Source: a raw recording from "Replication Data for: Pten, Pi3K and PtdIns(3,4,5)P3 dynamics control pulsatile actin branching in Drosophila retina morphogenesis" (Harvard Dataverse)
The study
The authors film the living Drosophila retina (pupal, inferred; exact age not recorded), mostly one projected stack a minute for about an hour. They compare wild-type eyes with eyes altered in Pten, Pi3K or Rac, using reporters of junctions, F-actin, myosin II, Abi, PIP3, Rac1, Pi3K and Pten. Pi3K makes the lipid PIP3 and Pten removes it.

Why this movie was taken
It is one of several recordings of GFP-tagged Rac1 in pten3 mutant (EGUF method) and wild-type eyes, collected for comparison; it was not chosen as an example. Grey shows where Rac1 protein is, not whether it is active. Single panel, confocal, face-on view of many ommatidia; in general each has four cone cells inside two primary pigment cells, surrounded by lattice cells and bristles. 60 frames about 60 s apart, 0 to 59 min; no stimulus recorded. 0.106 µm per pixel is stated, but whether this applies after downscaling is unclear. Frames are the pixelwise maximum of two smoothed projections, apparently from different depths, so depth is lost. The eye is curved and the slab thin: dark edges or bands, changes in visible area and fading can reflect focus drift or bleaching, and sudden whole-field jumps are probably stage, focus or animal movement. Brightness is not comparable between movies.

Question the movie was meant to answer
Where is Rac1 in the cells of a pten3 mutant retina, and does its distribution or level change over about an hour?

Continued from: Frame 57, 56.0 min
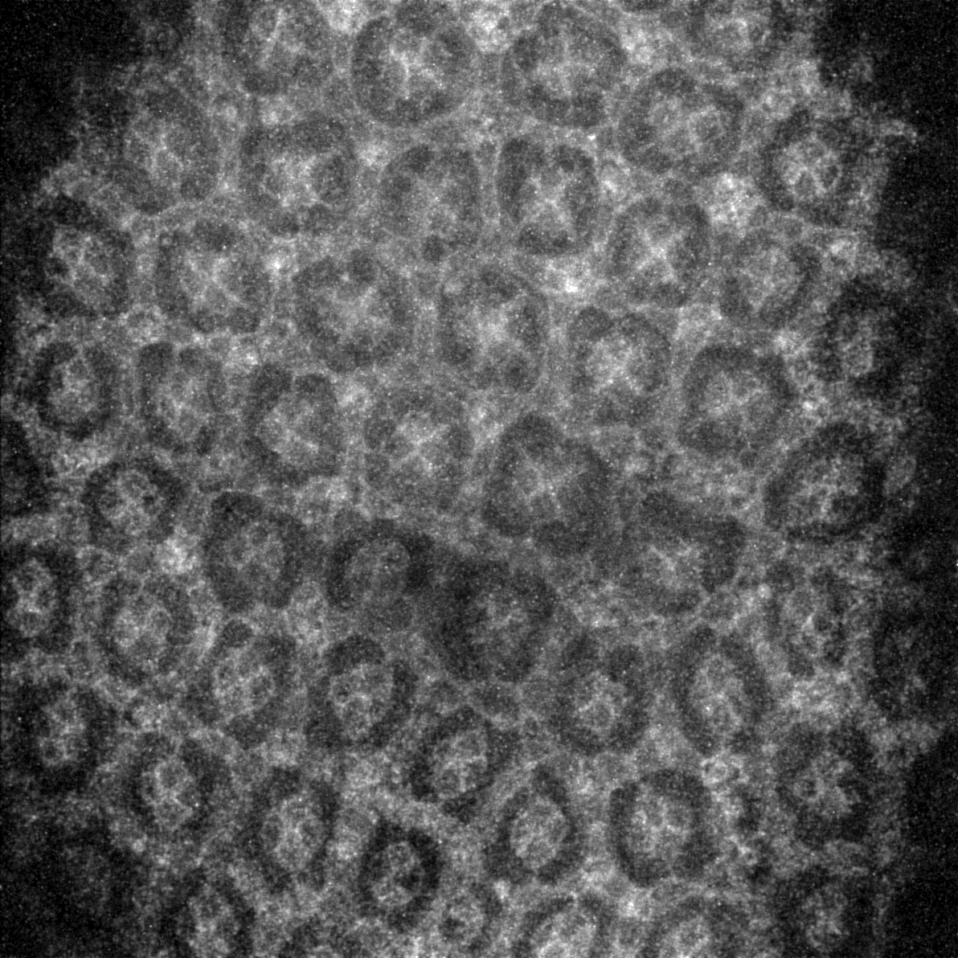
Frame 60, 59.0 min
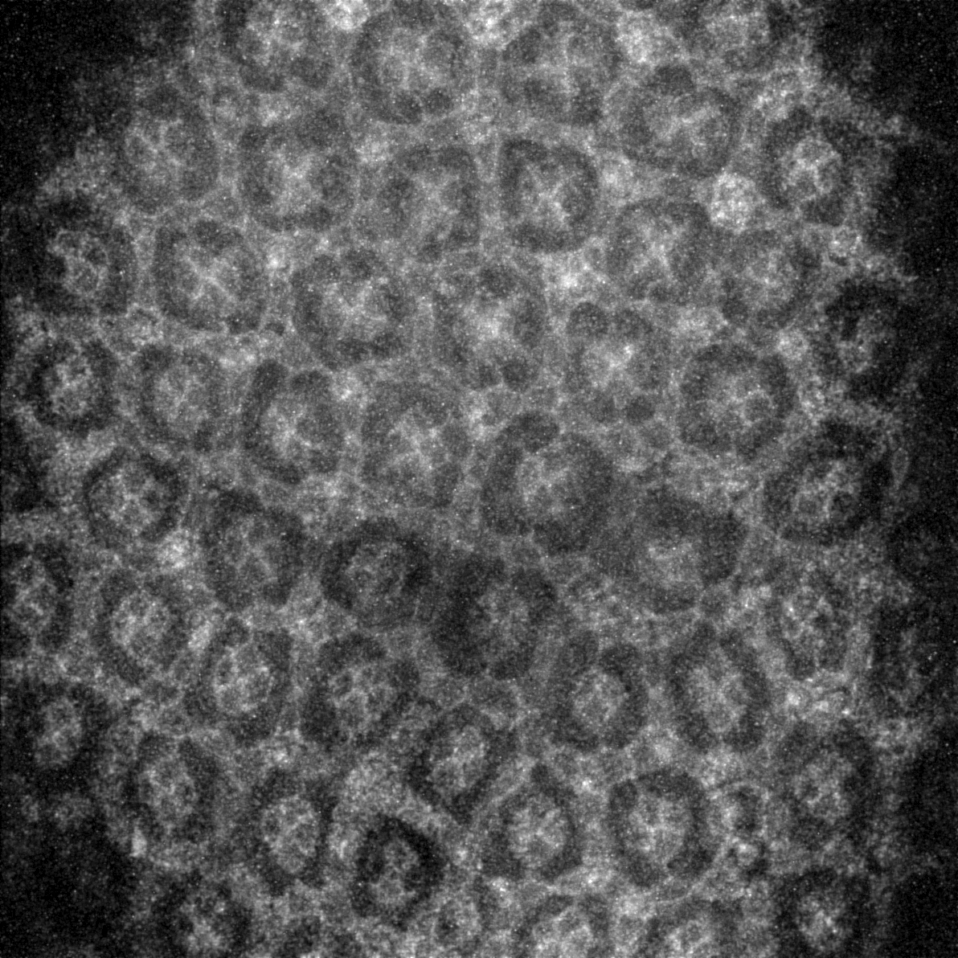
Rac1 ends the recording in the same cells where it began, richer in cone cells and bristle groups than in primary pigment cells, with no neighbour exchange visible over these three minutes. In the ommatidium at the left of the dim band, the cone group becomes a nearly smooth Rac1 pool at 58 min, then shows faint internal contacts again at 59 min, inside a more complete primary pigment ring. Rac1 could briefly leave and rejoin those membranes, but the ring changes too and the signal there is weak, so sampled depth and noise explain both more simply.

Small, round Rac1-poor profiles still lie within the primary pigment territory of several central ommatidia. Similar profiles were present at the start, so they are lasting structures, probably nuclei, large organelles or lobes of the cells that exclude the protein, and not newly formed.

Over the hour, total Rac1 signal falls smoothly by about 40%. Cone cells and primary pigment cells fade by similar fractions, bristle groups slightly less, and cone contacts keep their contrast against the cell interiors. This even decline fits bleaching, with some focus change, better than loss of Rac1 from one site, but a modest real fall in level cannot be ruled out. Pten loss is accompanied by no sustained relocation of Rac1, and its activity remains unmeasured.

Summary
The pupal retina is an epithelium of ommatidia, each with four cone cells inside two primary pigment cells, bordered by lattice cells and bristle groups. In other epithelia, active Rac1 recruits WAVE/SCAR to build branched actin that expands contacts against myosin tension. Pten loss should raise PIP3, which can favour Rac activation.

From 0 to 59 min, Rac1 stayed in the same cells: rich in cone cells and bristle groups, dimmer in primary pigment cells, and along thin lattice borders. Upper-field cone groups showed mainly a central cross and lower-field groups an outline around each cone cell, and both patterns lasted all hour. Contacts that seemed to sharpen and blur between minutes mostly reflect noise. Total signal fell smoothly by about 40%. One local change was slow and directional: a four-way lattice junction below the dim band, present from the start, opened from about 10 min into a short contact between two lattice cells, about 1 µm longer by the end if the stated scale holds. Ommatidia entered and left view at the margins as a curved eye drifted about half an ommatidial spacing. I saw no complete neighbour exchange.

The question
The movie answers partly. Location is clear at cell level: from 0 to 59 min, Rac1 is enriched in cone cells, especially at their contacts, and in bristle groups, with a diffuse, weaker pool in primary pigment cells. That distribution does not reorganize. Two wild-type recordings with the same reporter show the same ranking of cells, and cone crosses or outlines depending on position, so no gross mislocation is evident; subtle differences are not tested. Level is not resolved: cone, primary pigment and bristle signals fall by about a third to two-fifths, while cone contacts keep their contrast against cell interiors. The tissue in both wild-type recordings fades at least as much, so the decline is not special to Pten loss and is probably bleaching with focus drift. A modest real loss is not excluded, and Rac1 position does not report its activity.

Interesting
1. Several upper-field ommatidia contain more than two rounded Rac1-poor profiles in the primary pigment territory, at both the start and the end. Two primary cells have only two nuclei, so some are probably vacuoles, other organelles or cell lobes. Wild-type primary cells also show dark lobes, mostly at their ends, in longer, smoother crescents, so the extra profiles may or may not reflect Pten loss. Confidence is low to moderate; nuclear, membrane and lysosomal markers in z-stacks would tell.

2. The four-way lattice junction below the dim band opened over tens of minutes while its Rac1 outline persisted. It could be a contact expanding under branched actin, or half of a neighbour exchange. Confidence is moderate that the geometry changed and low about the cause, since depth also drifts. Filming a junction marker with F-actin, myosin II and a Rac activity sensor would separate these.

3. Lattice cells below the dim band are rounded and clustered, whereas the wild-type recordings show slim, mostly single-file lattice cells around regular hexagons. Pten loss increases cell growth in other fly tissues, so altered cell size, number or packing is possible. Confidence is low to moderate, since age and curvature may differ; counting and measuring cells in mutant and wild-type z-stacks at matched age would test it.

